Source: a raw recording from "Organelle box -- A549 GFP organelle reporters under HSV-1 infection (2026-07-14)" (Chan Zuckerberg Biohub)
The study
Live A549 human lung adenocarcinoma cells, each well carrying one GFP-tagged organelle marker, are left uninfected or given mCherry-tagged herpes simplex virus 1 (HSV-1) at MOI 3 and imaged on a spinning-disk confocal. The collection allows organelles, nuclei and viral signal to be followed together.

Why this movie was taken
It is one of 32 infected fields (wells C1, D1) for this marker; 16 uninfected fields (wells A1, B1) are controls. Nobody chose it for what it shows. Four panels of one field: top left, GFP-NCLN (endoplasmic reticulum marker), the archive's maximum projection, which may not span the full cell depth; top right, label-free phase reconstructed from brightfield, one plane; bottom left, the virus's mCherry, a marker that fills infected cells, one plane; bottom right, Hoechst (DNA), one plane. Six frames at 0, 3, 6, 9, 12 and 15 h after virus addition; 0.351 µm per pixel. Fluorescence is reduced in size, with fixed contrast and gamma 0.7; the brightest parts can saturate. Bleaching, drift and focus are uncorrected. Cells can move, divide or detach unseen between frames. Fields of one well may overlap and are not independent replicates.

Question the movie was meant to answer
Do the ER marker, cell shape, nuclear DNA stain and viral mCherry signal change over 15 h after virus addition and, if so, when and in which cells?

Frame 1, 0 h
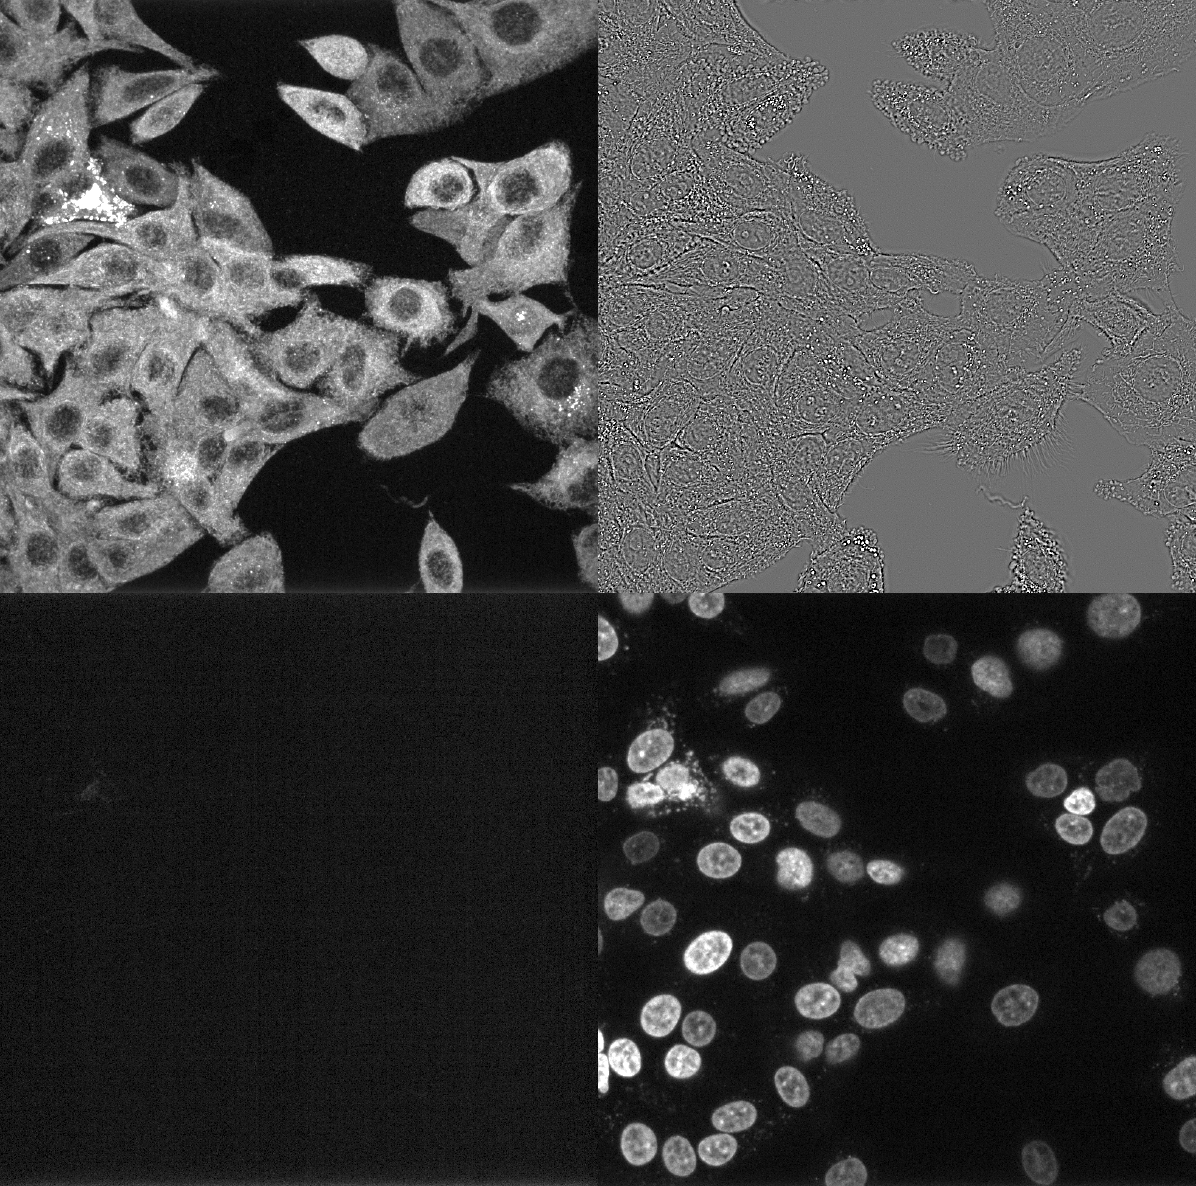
These A549 cells are lung epithelial cells growing as a crowded island beside open ground, and they have only just met the virus, so this frame is close to an uninfected baseline. GFP-NCLN marks nicalin, an ER membrane protein that in other work helps the translocon insert multi-spanning membrane proteins. The ER fills each cytoplasm out to the margins and leaves nuclei as dark ovals, densest around the nucleus in several cells. Marker level varies from cell to cell, so later changes must be judged within individual cells. Border cells are spread and anchored, one with a fringe of fine retraction fibres. Most Hoechst-stained nuclei are smooth ovals with mottled chromatin, as expected in interphase.

HSV-1 is known to deliver its genome to the nucleus, replicate there, push host chromatin aside and use the ER to make its glycoproteins. The experiment asks whether those demands reshape ER, nucleus and cell. No cell shows clear mCherry, as expected before viral gene expression. One cell in the island is packed with bright granules in both the GFP and Hoechst channels, with a trace in mCherry; this is probably autofluorescent or lysosomal material in a stressed cell, rather than ER or infection.

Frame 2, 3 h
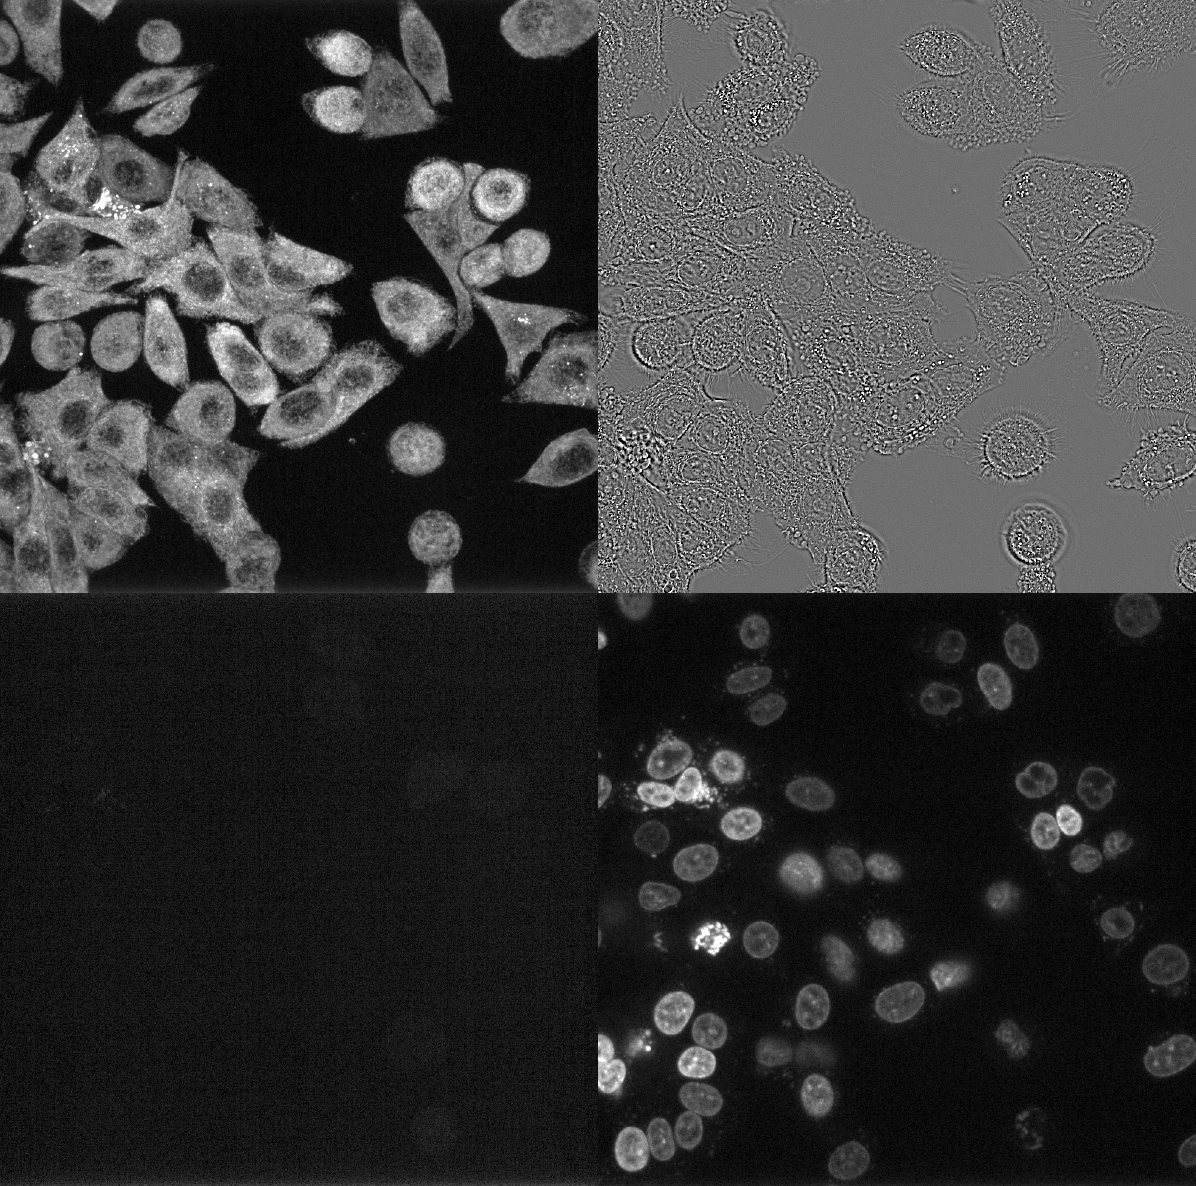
The cells are giving up their spread shape, and the first viral gene expression is just becoming detectable. At the island edge and in the right-hand cluster, cells have rounded up and gaps have opened; cell cover falls from about 67% to 53% of the field. Three uninfected fields gain cover over the same interval, so routine handling is an unlikely cause. The isolated border cell is now a ball ringed by fine retraction fibres, so its body withdrew while tethers held, probably through loss of adhesion and actomyosin remodelling.

mCherry is barely above background in a few rounded cells: the upper pair, the right-hand pair, the border ball and, brightest, a second ball near the bottom edge. Some of their nuclei have darker interiors with Hoechst stain toward the rim, as early replication compartments would produce, but rounding also shifts the focal plane. Not all rounding is cytopathic. One round island cell has bright, clumped chromatin and no clear nuclear void in its ER, probably mitosis. Beneath the right-hand pair, a nucleus of about 217 µm² has given way to two of about 90 µm² in two round bodies, as division would produce. Rounding packs NCLN-marked ER into smaller footprints, so brightness is no measure of ER amount.

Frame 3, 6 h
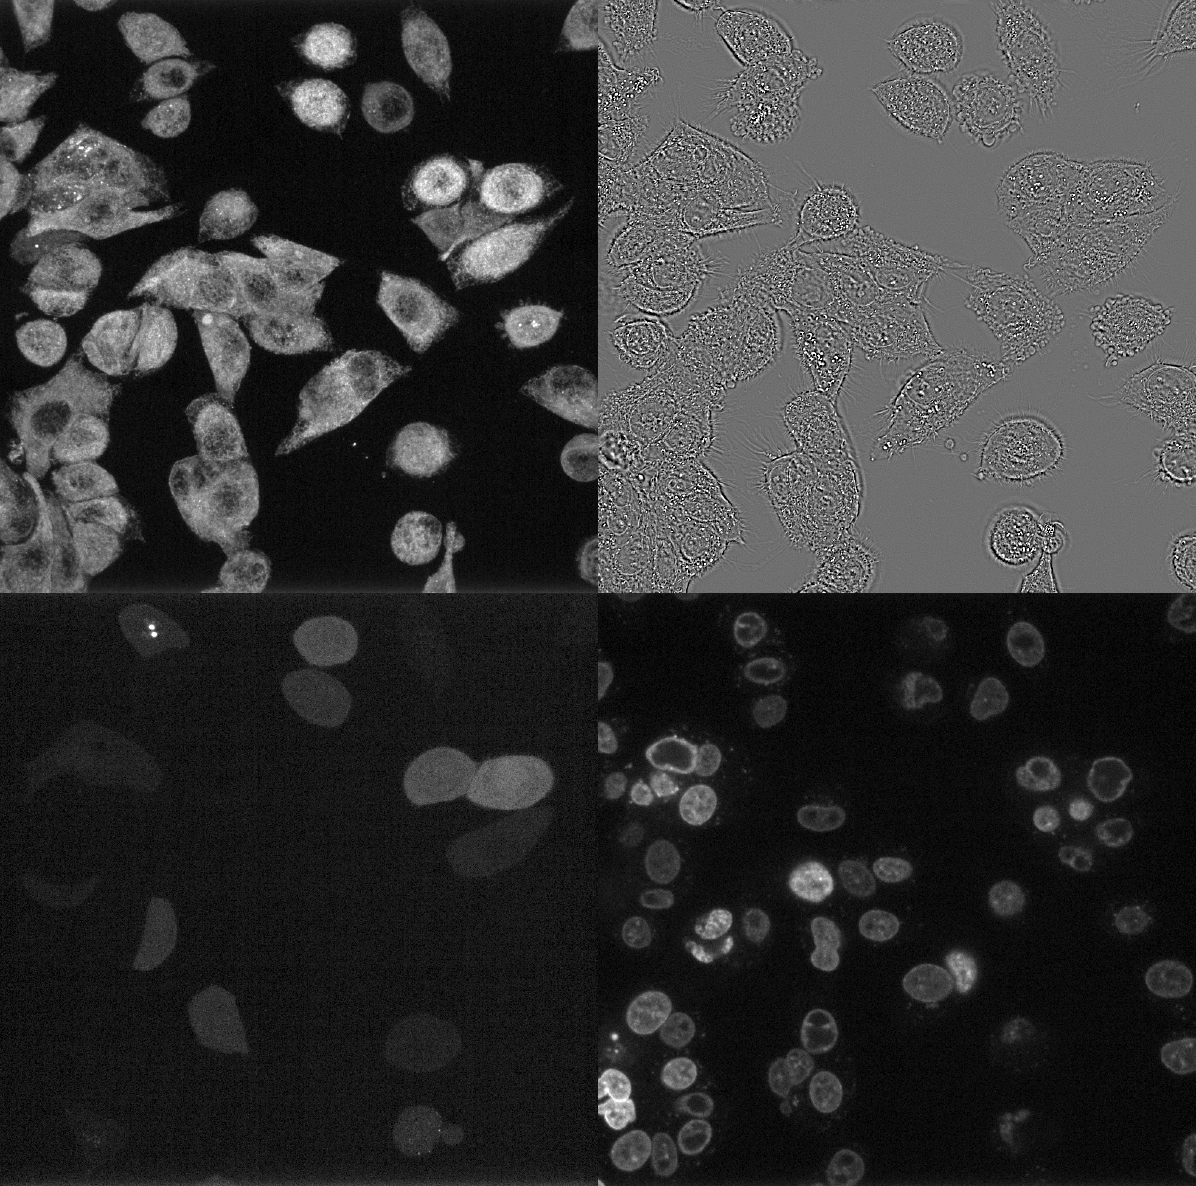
Viral gene expression is now unmistakable but uneven, reaching about 30% of the cell area. mCherry fills the rounded upper pair and two right-hand cells that were barely positive at 3 h, supporting the earlier reading, while new, dimmer positives appear in the island. Many neighbours remain dark; onset of HSV-1 expression is known to differ between cells by more than 3 h (PMC5671993).

Several positive cells have nuclei with Hoechst pushed into rims and partitions around dark interiors, probably growing replication compartments displacing host chromatin, although the virus's DNA is not labelled. One right-hand nucleus has grown from 162 to 210 µm² but was 192 µm² at 0 h, so swelling is not yet clear. Two bright mCherry spots lie over another such nucleus; their identity is unclear.

In the upper-left island, two neighbours with different NCLN levels at 3 h now share one outline with even NCLN, even dim mCherry and two nuclei, one rimmed and one filled. Local fusion would explain this; overlap is possible. The presumed daughters beneath the right-hand pair also appear as one elongated, evenly positive body with two nuclei.

The island is splitting into clumps. A triangular right-hand cell and a cell beside the upper pair, both without clear mCherry, have retracted into knobbly balls, so shape loss and blebbing are not confined to visibly positive cells. NCLN-marked ER shows no clear infection-specific rearrangement. The clumped chromatin has become two masses, consistent with mitotic exit, though fragmentation remains possible.

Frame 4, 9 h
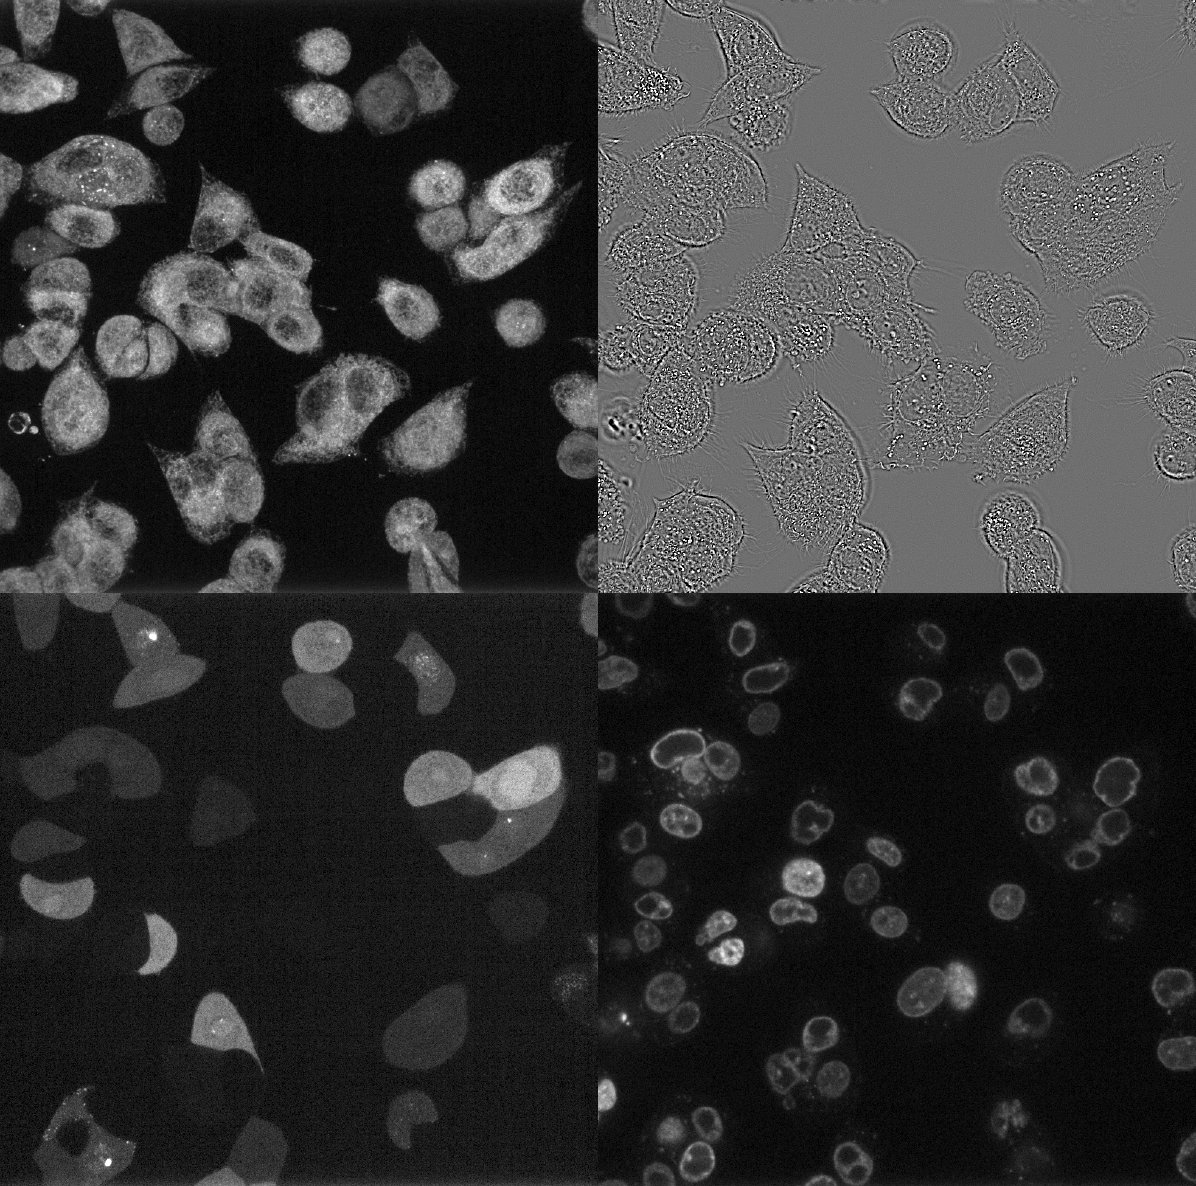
Viral gene expression is strengthening and recruiting more cells, now about half of the cell area. mCherry rises in the right-hand pair and their lower neighbour and climbs sharply in the upper elongated cell, which was only faint at 6 h; a triangular island cell and the small right-hand ball turn dimly positive. Later positives could reflect slower primary infections or early spread. Puncta now dot several positive cells, possibly mCherry accumulating in lysosomes.

Chromatin displacement follows expression: 13 of 20 measured nuclei in positive cells have a Hoechst rim around a darker interior, against 1 of 16 in dark cells. The upper elongated cell's nucleus has just joined them, as expanding replication compartments would produce. By contrast, the mCherry-dark central cells keep a smooth, more evenly stained nucleus and spread ER.

Rounding is reversible in some positive cells: the lower-right ball has re-spread into a teardrop while its mCherry increased. NCLN follows these shape changes without a consistent infection-specific ER pattern.

The two bright chromatin masses, now about 90 to 95 µm² each, lie beneath NCLN-marked bodies parted by a crease and are duller than the mitotic clump was. Division probably completed, though a small Hoechst bud on one suggests missegregation or later damage.

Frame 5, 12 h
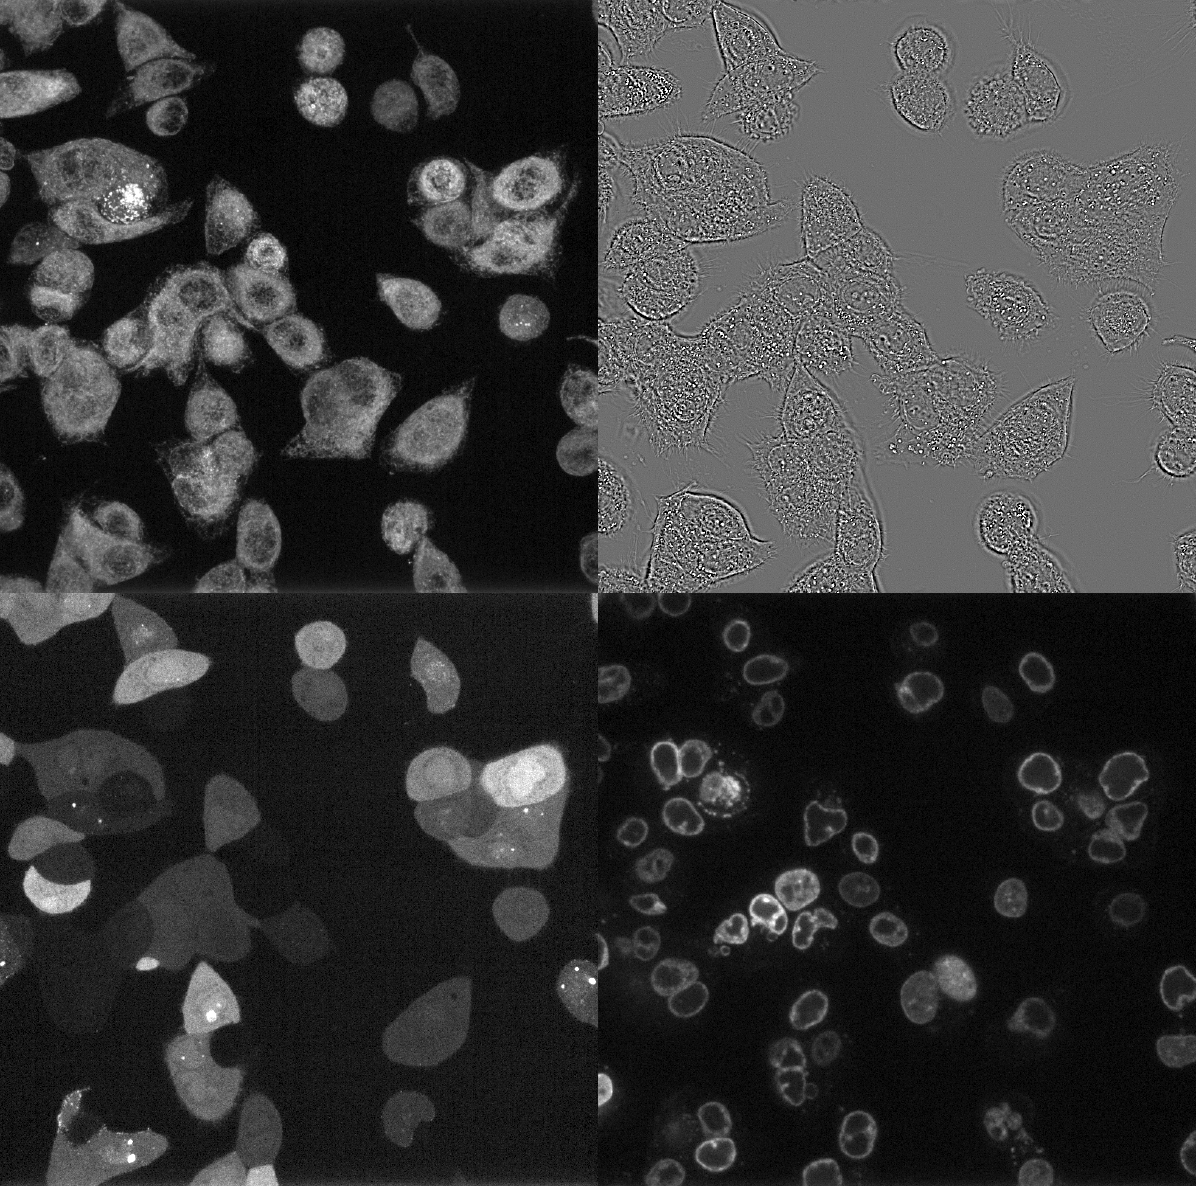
Viral expression now reaches about three-quarters of the cell area, and some cells may be sharing cytoplasm. In the central island, previously mCherry-dark territory gains a dim, even signal spanning several nuclei, while the bright crescent-shaped cell beside it vanishes, leaving a small bright remnant. Fusion diluting its mCherry would explain both; crescent-cell loss or movement out of plane, plus independent late expression, would too. Elsewhere, the upper-left elongated cell, the lower island cluster and the right-hand ball brighten strongly.

Chromatin displacement takes its largest step: 26 of 34 measured nuclei in positive cells are now rimmed, against 1 of 7 in dark cells. The right-hand pair's left nucleus has opened from a lumpy shape into a thin Hoechst rim and has grown from 153 µm² at 0 h to 218 µm², in line with HSV-1 nuclear enlargement by 12 h in Vero cells (PMC6832731). The presumed daughter nuclei now have bright rims and dark pockets, as infection would produce. Small Hoechst bodies beside them could be micronuclei, or nuclear DNA blebs as HSV-1 causes in fibroblasts (PMC13506004). The adjoining two-nucleus cell stays mCherry-dark with filled nuclei.

Some rounded island cells have re-spread, so rounding is not terminal, but total cell cover does not recover. NCLN forms clearer rings around some nuclei, probably partly through flattening. The granule-packed cell is again prominent, in an mCherry-dark hollow, suggesting overlap or engulfment.

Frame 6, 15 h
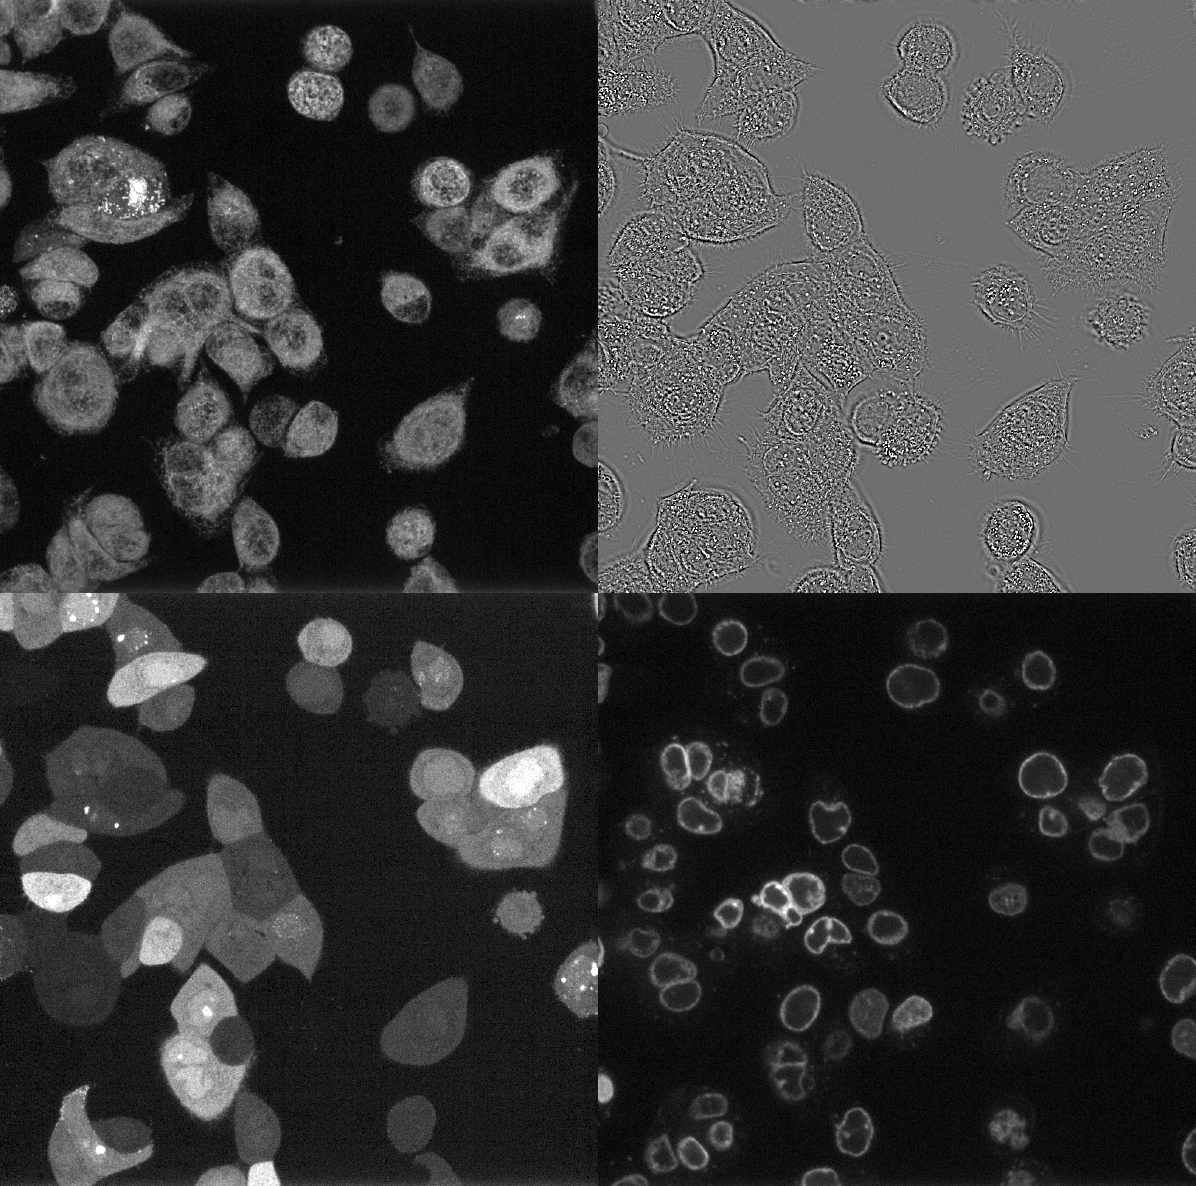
Viral expression is still rising, to over 90% of the cell area, and the central island now argues against wholesale fusion. mCherry strengthens there to different levels with sharp borders between neighbours, so many cytoplasms remain separate. The bright remnant is now a sizeable bright cell body, so my 12 h idea that the crescent cell was lost or diluted is weakened; it was probably partly hidden or out of plane. Local fusion remains possible: on the island's right side, two NCLN-marked bodies now look like one outline with two nuclei and even, dim mCherry, though overlap could mimic this.

Chromatin displacement advances in the upper pair, where a lumpy nucleus has become a thin Hoechst rim and grown from 211 to 270 µm². The mCherry-dark two-nucleus cell has rounded into two bodies with different NCLN levels, so it was probably two cells; their nuclei stay filled. Rounding therefore still occurs without detectable viral expression. The small right-hand ball and a newly dim-positive upper cell have knobbly margins, suggesting blebbing; both looked knobbly at 6 h while mCherry-dark, so this need not be late injury. NCLN mostly still follows cell shape, but in the upper pair, already round for hours, it has become coarsely mottled, so rounding alone may not explain that texture.

